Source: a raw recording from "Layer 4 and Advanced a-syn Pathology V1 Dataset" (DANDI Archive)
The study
Alpha-synuclein preformed fibrils, which seed Lewy-like aggregates, were injected into mouse primary visual cortex (V1). Neuronal calcium was then imaged in vivo, in layer 4 at 3-6 months and, in another mouse line, at an advanced stage of pathology. The files do not say whether this mouse received fibrils or was a control.

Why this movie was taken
It is one of many runs collected to follow V1 activity after injection, here at 3 months. It is labelled DG, read as drifting gratings; stimulus times are not stored. The live Scnn1a-Cre mouse expresses GCaMP8s mainly in layer 4 excitatory neurons; it brightens when they fire and does not label aggregates. Two-photon imaging, one plane, 10 frames/s; depth and scale not recorded. Left: fluorescence, fixed contrast. Right: same field, dF/F above each pixel's 30th percentile in this clip, black 0% to white +108%; fine speckle is noise, embossed edges are tissue motion. The clip is raw frames 612-1211 of 1500, four averaged per frame (0.4 s each), 0 to 59.6 s, so brief events are blurred. Frames were rigidly aligned, smoothed and downsized; the clip was not chosen for its content.

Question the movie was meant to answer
Which labelled neurons change in calcium during the visual stimulation run, when, and how are those changes distributed across cells and time?

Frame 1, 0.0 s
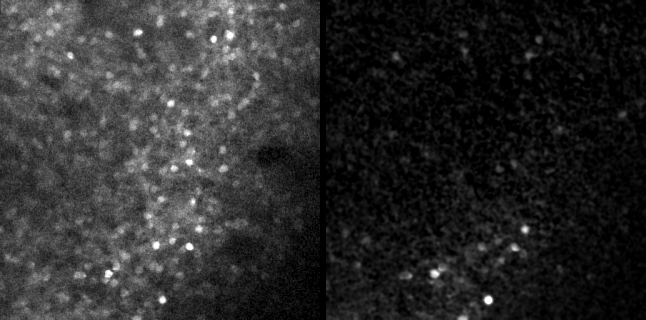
Layer 4 excitatory neurons of V1 receive visual input from the thalamus (dLGN) and pass it to other layers, mostly layer 2/3, while recurrent excitation and local inhibition shape how strongly they fire. When such a neuron spikes, voltage-gated channels admit calcium, GCaMP8s binds it and brightens, and the signal fades as calcium is pumped out and buffered. The run asks which cells respond, presumably to drifting gratings, and whether activity is altered months after injection; aggregates are invisible here, and this mouse's treatment is unknown.

Activity is already under way but sparse and uneven. A loose group of somata near one edge of the labelled population stands well above its own baseline, several strongly, while most other neurons are near theirs, with only faint rises scattered among them. Neighbours might share visual-field position or local input, but one frame cannot separate a grating response from spontaneous firing. Several of the brightest cells in raw fluorescence, far from this group, show little dF/F, so their brightness probably reflects high indicator expression or steadily raised calcium rather than a current burst. The dark, cell-poor patches are probably blood vessels or their shadows, and the dim flank may hold less indicator or be poorly illuminated.

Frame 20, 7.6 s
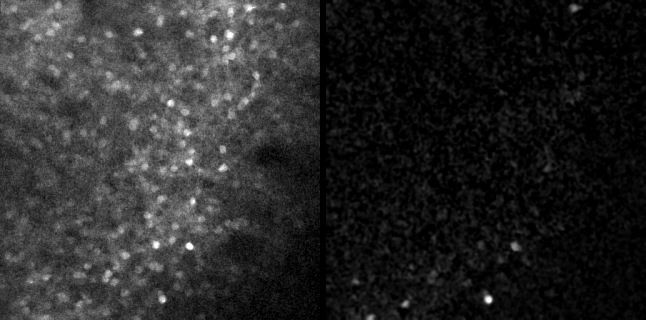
The initially active group quiets cell by cell rather than as a unit, so its neurons do not share one common burst. One soma loses half its calcium signal within about 1.2 s and is weak by 3.6 s. Another, strong at the start, drops by 1.2 s, surges again by 2.4 s, then declines to a faint remainder by 7.6 s. The neuron nearest the edge stays high apart from a partial fall at 5.6 s. A fourth swings instead of holding steady: it is low at 1.6 s, up by 3.2 s, at baseline by 5.6 s and up again by 7.2 s.

GCaMP8s signals typically decay in well under a few seconds after a short burst, so the lasting signals probably reflect repeated spiking, and each surge a new burst. Differing tuning or local input could produce these separate time courses, but spontaneous firing could too. Elsewhere a neuron beside the dark patch rises at 2.8 to 3.2 s, and a soma at the opposite edge is high at 6.8 to 7.2 s and already fading at 7.6 s. Calcium across the whole tissue also falls twice, at 0.4 to 1.6 s and 4.4 to 5.6 s, and recovers at 2.0 and 6.0 s. Such shared swings suggest common input to the neuropil, and small simultaneous drops in single cells partly reflect them; a slight displacement accompanies only the second recovery.

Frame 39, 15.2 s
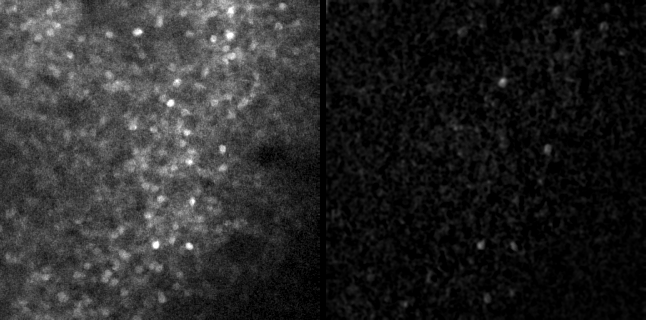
Activity passes from one sparse set of layer 4 neurons to another, with no burst across the population. The long-active soma near the edge loses calcium gradually from about 8 s, with a brief recovery at 11.2 s, and is faint by 14.0 s, probably as repeated spiking tapers. A nearby neuron, barely raised at 8.8 s, is strong by 10.0 s, highest at 11.2 s and faint by 14.0 s, while its close neighbour has already faded. Another soma near the same edge is up at 7.6 to 8.0 s and again, more strongly, from 10.8 to 12.0 s, as two separate bursts would produce. The opposite-edge soma is raised from 8.8 s, peaks near 10.8 s and then fades.

Two neurons in the middle of the population rise together at 14.4 s. One is still climbing at 15.2 s, and it also rose briefly at 10.4 s, so it probably fires in repeated bursts. Different tuning to successive gratings could produce such turnover, but so could spontaneous firing. Slight movement at 15.2 s may alter a few weak signals. Tissue-wide calcium dips again at 12.4 to 13.6 s; this shared fall in neuropil is not evidence that individual neurons are silenced.

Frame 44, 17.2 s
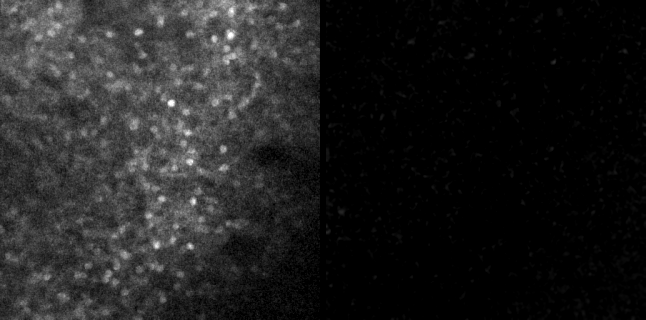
The active set shrinks until almost no layer 4 neuron stands above its baseline at 17.2 s. Of the two mid-population neurons that had risen, one is already faint at 15.6 s, while the other stays clear until then and is weak by 16.0 s. One replacement appears: a soma in the upper tissue brightens by 15.6 s, stays up through 16.0 s and fades by 16.8 s. Its roughly one-second signal fits a short spike burst followed by calcium clearance, unlike the long, probably repeated firing seen earlier.

Neuropil falls with the somata, and the lull is the fifth such low, after those near 1, 5, 8.4 and 13 s. The labelled cells keep their place and detail as it deepens, so focal drift is an unlikely cause. A cycle of about 4 s also paces the tissue in other drifting-grating runs of this study, but not in a spontaneous run from this mouse. The lull is therefore probably the gap between stimuli, when shared visual drive is weakest. Because signals below baseline are not shown, weak residual firing in single cells cannot be excluded.

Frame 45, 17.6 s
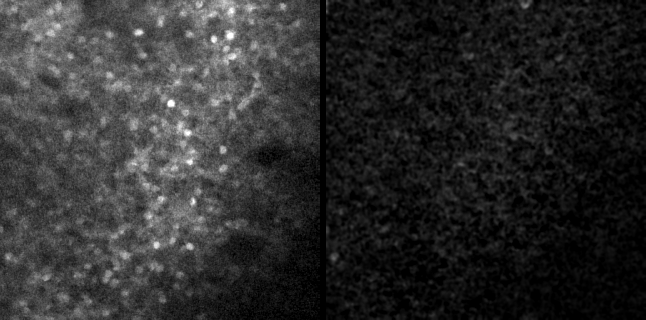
Shared calcium returns to the tissue within 0.4 s, while no layer 4 neuron in the middle of the population rises strongly. The rise is shallow and diffuse, spreading through the neuropil between somata, clearest in the upper tissue and weakest toward the lower margin. Many dendrites and axons taking up a little calcium together would produce this. It comes about 4 s after the previous recovery, on the cycle seen so far, so it is probably the onset of visually driven input. In layer 2/3, neuropil responses to moving gratings are stronger and more reliable than those of neighbouring somata [PMC5519560], which fits a neuropil rise with few firing cells. Labelled structures keep their positions through the change, so a shift of focal plane is unlikely to explain it.

Only two somata, both at the margins of the field, stand out faintly. The one near the originally active group appears as a ring, as expected for indicator kept out of the nucleus. Either could be starting to fire, but one weak frame cannot show whether it will last. This quick rebound strengthens the view that the preceding low was a pause in shared drive.

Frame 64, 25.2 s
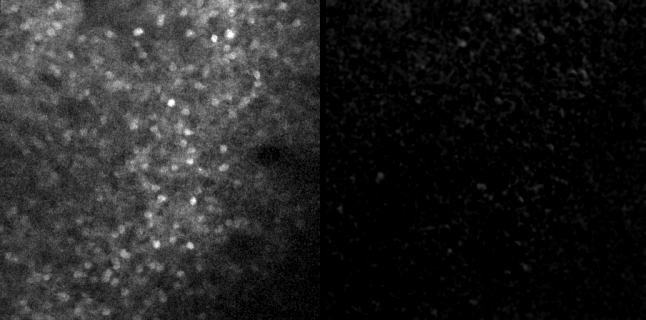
A few layer 4 neurons fire in brief, isolated episodes while most of the population stays near baseline. At 18.8 s two somata rise clearly: one beside the dark, probably vascular patch, the other among the labelled cells farther down the population. The first is back near baseline by 19.6 s, fitting a short burst; the second holds its signal through 19.6 s and is faint by 20.4 s, so it probably fires a little longer. The neuron beside the dark patch rises again, more strongly, at 22.8 s and falls by 24.0 s. A grating it prefers may have returned, but two events cannot exclude spontaneous bursts.

Neuropil and several other somata rise weakly at 22.0 to 22.8 s, about 4 s after the last shared rise, as repeated visual drive would produce. The diffuse signal drops at 23.2 s, returns at 23.6 to 24.4 s and is low again by 24.8 s, so the cycle is not the only influence; arousal or spontaneous input could add the extra rise. By 25.2 s no soma is strongly active. Neither faint marginal soma from 17.6 s shows a strong rise, so those signals were probably not the onset of sustained firing.

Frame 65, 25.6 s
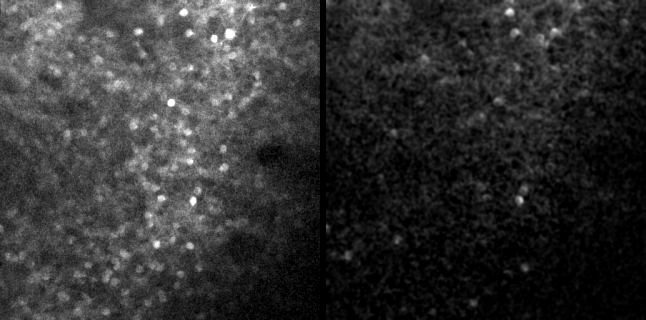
Many layer 4 neurons rise together within 0.4 s, ending the brief quiet and giving a more synchronous onset than the isolated episodes before it. The clearest are one soma close to the upper margin, which is barely visible in raw fluorescence at 25.2 s and bright at 25.6 s, a loose group of somata in the upper tissue, and two touching somata within the dense labelled band, the lower one stronger. Most other cells stay near baseline. Neuropil lifts sharply in the upper, more strongly labelled tissue and hardly at all in the lower tissue.

Shared input could raise dendritic and axonal calcium broadly while bringing only some somata to fire. The rise falls on the 4 s cycle of earlier recoveries, so a new grating is the likeliest trigger, and its restriction to the upper tissue could reflect visual-field position or local connections. Some signals are one-sided crescents, a sign of slight displacement, but the labelled cells otherwise hold their place, so movement does not account for the synchronous rise. One frame cannot show which cells will keep firing.

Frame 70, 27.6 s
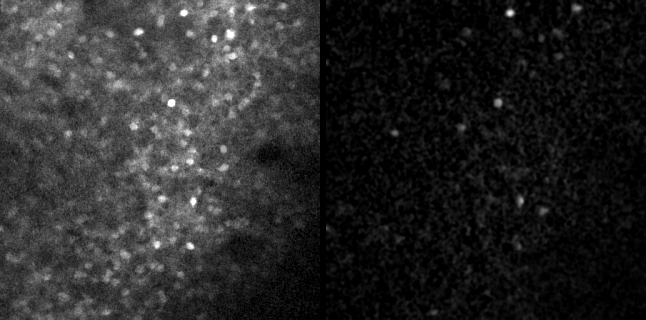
The synchronous onset resolves into a few layer 4 neurons with sustained calcium and many that drop out. The soma near the upper margin strengthens by 26.0 s and stays high through 27.6 s, confirming a real rise. A second soma, in the upper middle of the population and only faint at 25.6 s, becomes strong at 26.0 s, peaks at 26.4 s, then declines to a moderate level. Signals this long probably need repeated spiking. The upper group that rose at 25.6 s peaks at 26.0 s and has mostly fallen to half or less by 26.4 to 26.8 s, as a short shared burst would. In the touching pair the upper cell fades, while the lower cell weakens and then recovers to a moderate signal at 27.6 s.

Neuropil calcium peaks at 26.0 s, stays raised through 27.2 s and is low by 27.6 s, yet the two leading somata remain raised, so their firing probably outlasts the shared input. The crescents around some bright cells may still be movement. A grating preferred by these scattered neurons is plausible, but so is spontaneous firing. The second soma is also bright in raw fluorescence when its dF/F is low, so high resting brightness does not mean a neuron is unresponsive.

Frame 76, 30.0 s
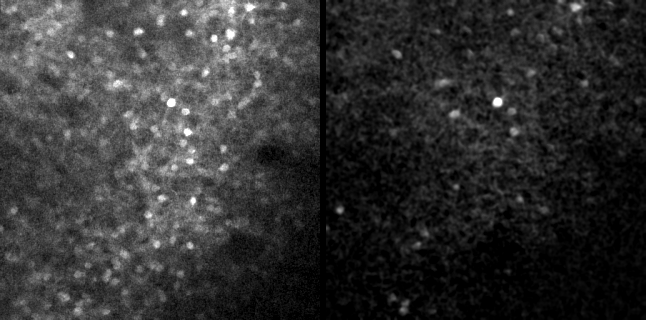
After a lull, one layer 4 neuron fires again and others then join it. The upper-middle soma never returns to baseline: it holds a moderate calcium signal through 28.8 s, rises by 29.2 s and is strongest at 30.0 s. This stepwise climb probably reflects renewed spiking that adds calcium faster than it is cleared. The soma near the upper margin instead falls to less than half its earlier peak by 28.8 s and stays at that level, probably through low-rate firing, so the two neurons that shared the previous episode now part ways, as different tuning or local input could produce.

Several neurons around the leading cell become clear mainly at 30.0 s, while a soma at the far margin rises earlier, by 29.2 to 29.6 s. Neuropil also climbs from 29.2 s, most in the upper and middle tissue, consistent with shared input. This comes about 4 s after the last collective onset, the same spacing as the earlier shared rises, so a new grating is a likely cause, though individual stimulus times are unknown. The leading neuron's sustained climb is the firmest evidence of firing.

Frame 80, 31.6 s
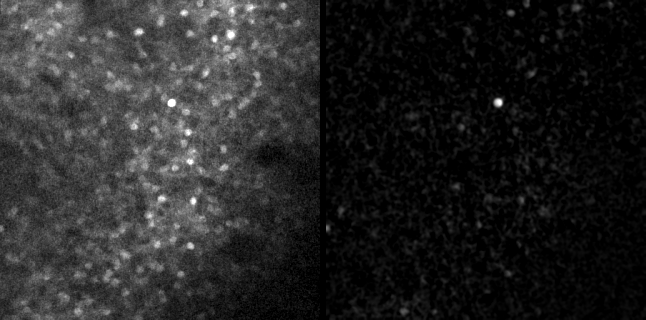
The recruitment collapses back to one layer 4 neuron. The upper-middle soma holds strong calcium through 31.2 s and is only slightly lower at 31.6 s, while the cells that joined it fade: its immediate neighbours are weaker at 30.4 s and faint by 31.2 s, and the far-margin soma, still strong at 30.4 s, falls to about a third of that by 31.6 s. The leading neuron has now been above baseline since 25.6 s, too long for one GCaMP8s transient, so it probably keeps spiking after its neighbours stop. Strong tuning to a continuing grating, recurrent drive or high intrinsic excitability could sustain it.

Neuropil calcium holds through 30.8 s and then falls to a low by 31.6 s, consistent with waning shared input at the end of a stimulus cycle, although slight displacement at 31.6 s may add to the fall. The neighbours begin to fade before the neuropil does, so loss of shared drive is not their only limit. The leading cell's persistence through the field-wide drop supports real firing. Separately, a soma low in the population rises briefly at 30.8 s and is faint by 31.2 s, perhaps a short burst.

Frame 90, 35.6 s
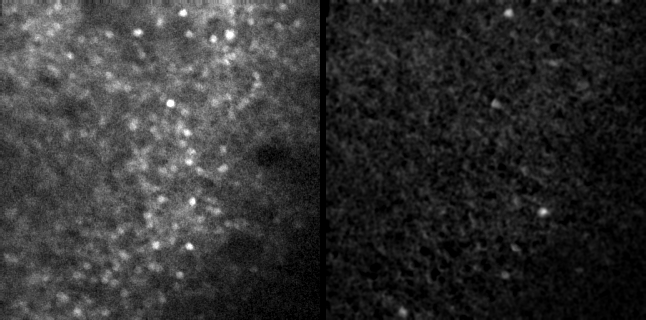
Firing moves from the long-active upper-middle neuron to a mostly separate set lower in the layer 4 population. The upper-middle soma loses calcium gradually, from strong at 31.6 s to a weak, one-sided signal by 35.6 s. This decline is slower than clearance after a short GCaMP8s burst, so its spike rate is probably tapering rather than stopping abruptly.

Meanwhile a soma on the flank of the lower dense band, faint at 32.8 to 33.6 s, becomes strong by 34.4 s and remains high at 35.6 s. Two somata below it are also clear at 34.4 s but weaken by 35.6 s, and one at the lower margin builds more slowly and persists. Neuropil first lifts around the lower group at 34.4 s, suggesting shared local input, perhaps from a new grating, though spontaneous activity could do the same.

By 35.6 s the neuropil rise is field-wide while fewer somata stand out; slight tissue movement is also evident, so that broad rise is weak evidence of network activation. A soma at the upper margin also strengthens from 34.8 s.

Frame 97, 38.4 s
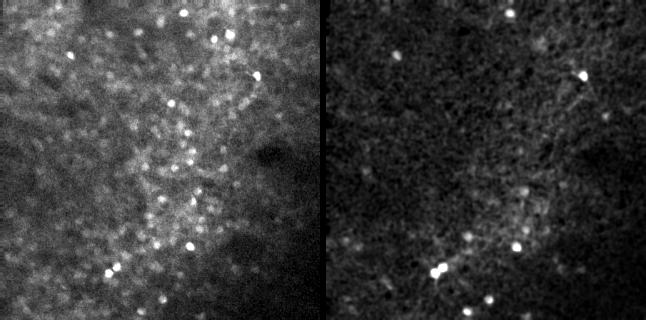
Layer 4 firing restarts locally in the lower dense band, then recruits scattered neurons elsewhere, making this one of the clearest collective episodes so far. The long-active upper-middle soma has faded by 36.8 s, while the flank soma only falls to about half its earlier peak. Neuropil within the band lifts first, roughly doubling at 36.4 s; by 36.8 s two somata there are strong, with weaker neighbours. One holds high calcium through 38.4 s, probably by repeated spiking, while the other drops to moderate by 37.6 s. Because the band brightens as a patch while calcium in the upper tissue is falling, shared local input or recurrent excitation explains it better than focal drift, although the tissue also shifts slightly here.

Distant somata toward both upper flanks join from 37.2 to 37.6 s. Of a touching pair farther along the band, one cell jumps at 38.0 s and both are intense at 38.4 s, as neuropil brightens across the field and most strongly in the band. Thin processes light up beside the pair and beside the upper-flank cell nearer the dark patch, probably dendritic calcium accompanying spikes. The field-wide lift at 38.0 s falls on the 4 s cycle, so a grating could drive this later recruitment, but the band started earlier, perhaps from spontaneous or recurrent activity.

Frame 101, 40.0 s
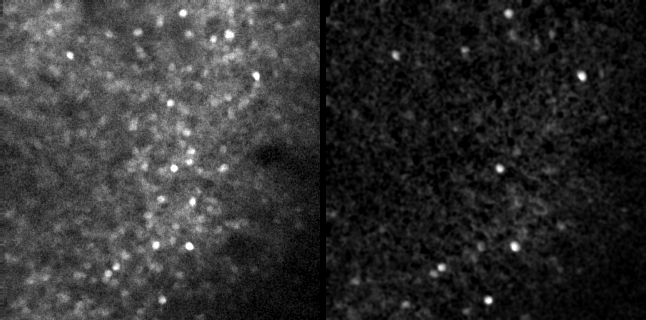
The collective episode wanes cell by cell, after recruiting one more strongly active layer 4 neuron. A soma in the middle of the population, only weakly raised at 38.4 s, is intense by 38.8 s and then declines gradually to a still-clear signal at 40.0 s. This abrupt onset and slower fall fit a burst of spikes followed by calcium clearance, perhaps with some continued firing.

The touching pair decays through the interval. Its lower cell, the brighter at 38.4 s, is the fainter by 39.6 s, so even these adjacent neurons probably stop firing at different times. The lower-band soma and the three upper somata remain raised, which favours sustained firing. Of the two lower-margin cells, one persists while the other falls to about a third of its peak.

Neuropil calcium in the band falls to about half its 38.4 s level by 40.0 s, and the process below the upper-flank soma loses its dF/F signal by 39.2 s, consistent with falling shared input and dendritic activity. The tissue as a whole is still above its baseline at 40.0 s, so shared drive has weakened rather than gone, and slight displacement may affect the faintest signals. Neither a grating response nor spontaneous firing is excluded.

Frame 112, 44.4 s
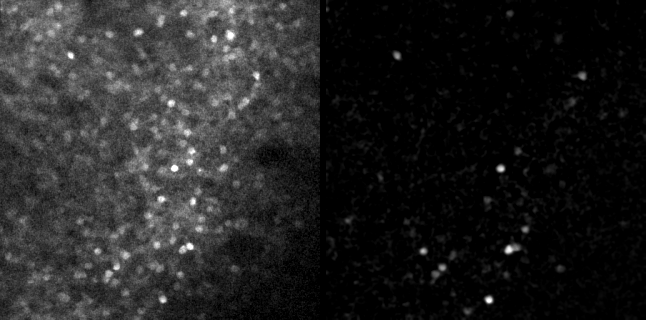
After a brief pause, the collective episode rekindles in the lower dense band of layer 4. By 40.8 s neuropil calcium lifts there and a neuron touching the persistent band soma joins it; by 41.2 s another soma just above is strong, and the fading touching pair farther along and a lower-margin cell surge again. Both upper-flank cells also strengthen, so the renewed drive reaches beyond the band.

Recruitment then staggers. The mid-population soma, dimmest at 40.4 s, recovers to a maximum by 42.8 to 43.2 s, probably through a second bout of spiking. A neuron beyond the touching pair rises briefly at 41.2 s and bursts strongly at 43.2 s, when a soma on the upper flank near the dark patch also peaks. In the band, the newer partner outlasts the original cell by 44.4 s.

Collective rises have recurred roughly every 3 to 5 s since 25.6 s, around the 4 s cycle that the tissue as a whole keeps in grating runs, but this one starts somewhat early in the band, so local recurrence probably shapes the timing as well. The abrupt field-wide fall at 44.4 s includes neuropil; labelled structures stay in place, so it is probably the end of shared drive rather than movement. Several somata remain clearly raised through it.

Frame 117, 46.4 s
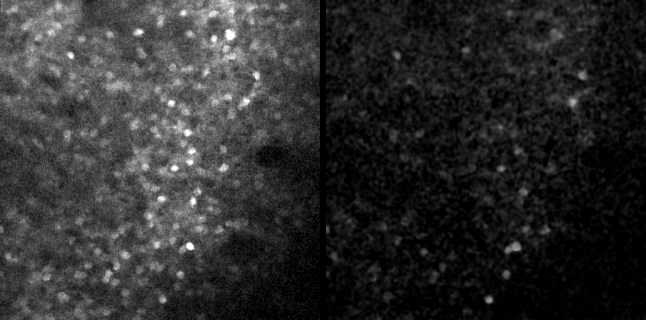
The layer 4 episode winds down for about 1.2 s, then activity starts again through mostly different neurons. The mid-population soma loses calcium smoothly, from strong at 44.4 s to about half that by 46.4 s, and the lower-margin, upper-flank and farther touching-pair cells also decline at first. This fits calcium clearance with little new spiking. In the adjacent band pair, the partner that dominated at 44.4 s falls, while its neighbour holds its signal and is the brighter by 46.4 s, so these touching cells again part ways.

Neuropil is lowest at 45.6 s, lifts at 46.0 s and rises broadly by 46.4 s, most in the upper tissue. The soma below the upper-flank cell near the dark patch then brightens with an adjoining process, the upper-flank cells themselves recover a little, and another soma below the band pair emerges. Labelled structures keep their positions, so movement is unlikely to explain the rise. Individual collective onsets are unevenly spaced, but the shared neuropil signal over the run so far fits a cycle of about 4 s, and this rise falls on it. Returning visual input is therefore the likeliest cause, with arousal or spontaneous activity able to shift single onsets.

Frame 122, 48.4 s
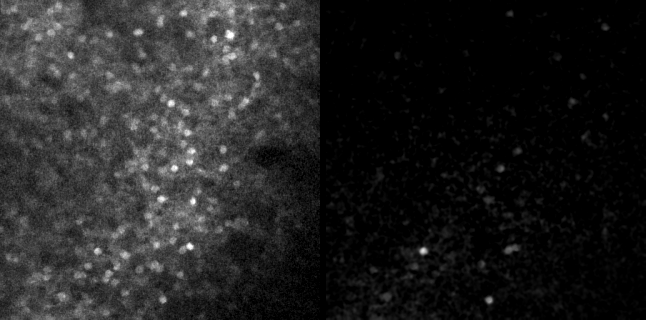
The renewed layer 4 activity is brief: shared neuropil calcium peaks near 46.8 s and then falls, recruiting few neurons strongly. The soma below the upper-flank cell peaks at 46.8 to 47.2 s and is faint by 48.4 s, while its adjoining process loses signal sooner, fitting a short spiking bout followed by clearance. Another upper soma becomes clear only at 47.6 s and is almost gone by 48.4 s, so recruitment continues as the neuropil falls. The lower-margin cell, which I described as declining, stays clearly raised, probably through continued spiking; the band pair weakens.

A soma farther out among the lower labelled cells rises by 47.2 s, weakens, then brightens abruptly at 48.4 s, probably with a second burst. Surrounding neuropil lifts slightly as the upper field reaches its low. This resembles the local start at 36.4 s and may reflect shared lower input, from a grating or spontaneous activity, though uneven tissue movement could contribute to the contrast.

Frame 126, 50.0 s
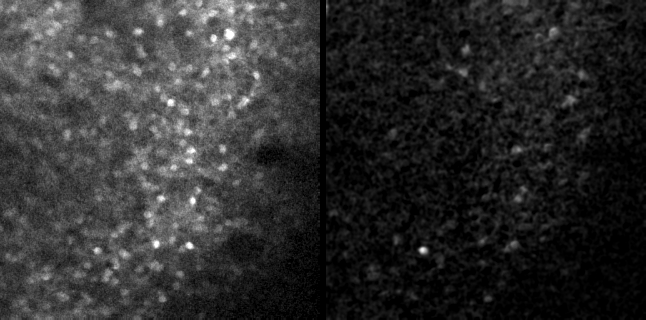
Layer 4 calcium shifts from a few lower neurons toward a diffuse rise across the tissue, without a strong new group of active cells. The outlying lower soma dims at 48.8 s, then climbs to its strongest by 50.0 s, so it probably fires again rather than simply clearing its last burst. The lower-margin cell fades steadily as neuropil calcium rises, so its firing is probably ending independently of any shared drive. In the band pair one cell weakens while its neighbour holds a low, steady signal.

The local neuropil lift I noted at 48.4 s vanishes by 48.8 s without recruiting neighbours, weakening its resemblance to the 36.4 s start. Neuropil then builds steadily to 50.0 s, most clearly in upper tissue and again about 4 s after the previous shared rise, as returning visual input could produce. An upper-flank soma near the dark patch strengthens by 49.2 s, and several upper cells rise from 49.6 s, one of them to a moderate level by 50.0 s. Dark-and-bright edges beside some somata at 50.0 s indicate movement, however, so the weaker late rises are uncertain.

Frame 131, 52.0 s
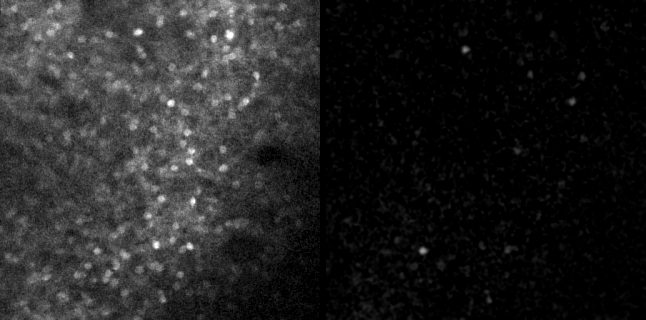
The diffuse rise resolves into a few firing layer 4 neurons as shared calcium drains from the neuropil, most sharply between 50.4 and 50.8 s. Of the weak upper rises I doubted at 50.0 s, three prove real. The two upper-flank somata near the dark patch become compact and clear by 50.4 s; the upper one then declines, while the lower holds through 51.2 s. A soma farther across the upper tissue climbs to its maximum at 51.2 s, after the neuropil fall, and is moderate by 52.0 s. Its late peak argues for continued spiking rather than passive clearance.

The neighbour below that soma, which had a thin process at 50.0 s, instead fades by 50.8 s. The outlying lower neuron stays strong through 51.2 s, then dims, probably as its repeated firing tapers.

Shared input may have brought a few cells to threshold, with tuning or recurrent drive sustaining them, but spontaneous firing remains possible. The near-uniform darkening at 52.0 s comes without displacement of the labelled cells and at the low point expected of the 4 s cycle, so it probably marks a pause in shared drive.

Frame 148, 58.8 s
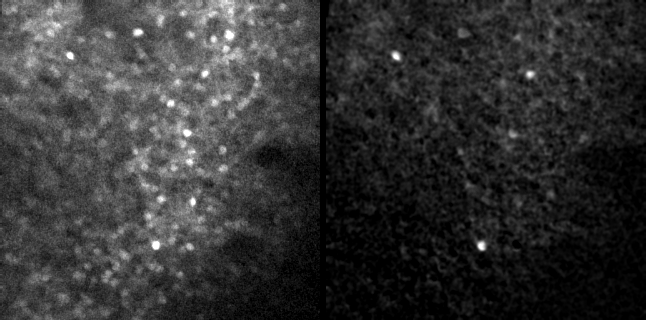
Layer 4 activity first shrinks to almost one neuron, then returns broadly in the upper tissue. The upper soma that peaked late and the outlying lower neuron fade to faint remainders by 53.2 s, consistent with calcium clearance as firing ends. Another lower soma, the one that fired near 11 s, rises from 53.6 s, is strong at 54.0 to 56.0 s, nearly returns to baseline at 56.8 s, and climbs again from 57.6 s to become intense at 58.8 s. It therefore probably fires in two bouts with onsets about 4 s apart, as a neuron driven on successive stimulus cycles would. A soma at the upper margin also fires, peaking at 54.0 s and fading by 56.4 s.

Neuropil calcium lifts weakly near 54.4 s and again at 55.6 s without recruiting many cells, falls by 56.4 s, then rises to its strongest of this interval at 58.8 s. One upper soma builds from 57.6 s, while another, weakly raised at 54.0 to 55.2 s, joins abruptly; both are intense at 58.8 s. Shared input could bring these few cells to threshold, but the active lower neuron sits where neuropil stays low, suggesting cell-specific drive. A grating response and spontaneous firing both remain possible for each cell.

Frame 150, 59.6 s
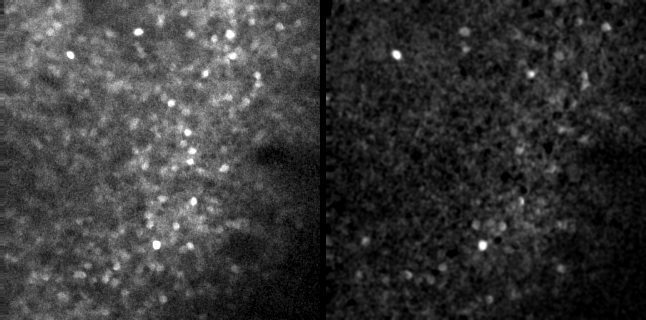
The three strongly active layer 4 neurons keep their calcium while the diffuse rise reaches the lower tissue. The lower neuron and one upper soma stay intense through 59.6 s, probably through continued spiking, whereas the other upper soma is still rising at 59.2 s and only slightly lower at 59.6 s. Neuropil around the lower neuron lifts at 59.2 s, after that cell was already intense, so this lift cannot have started its firing. It may reflect returning shared input or local recurrent activity.

At 59.2 s several further somata, mainly in the middle and dense band of the population, join at moderate strength, and most weaken by 59.6 s; two just above the lower neuron and several near the lower margin are weakly raised. Dark spots also appear in dF/F, but most mark somata that stay near their own baseline while the neuropil around them rises by 10 to 25%, so they show cells that did not join rather than a clear loss of focus. Slight movement may still affect the faintest rises. The clip therefore ends as it ran: sparse, changing sets of neurons fire against shared neuropil fluctuations. Those fluctuations follow a cycle of about 4 s that probably comes from the stimulus, but without stimulus times no single cell's firing can be assigned to a particular grating.

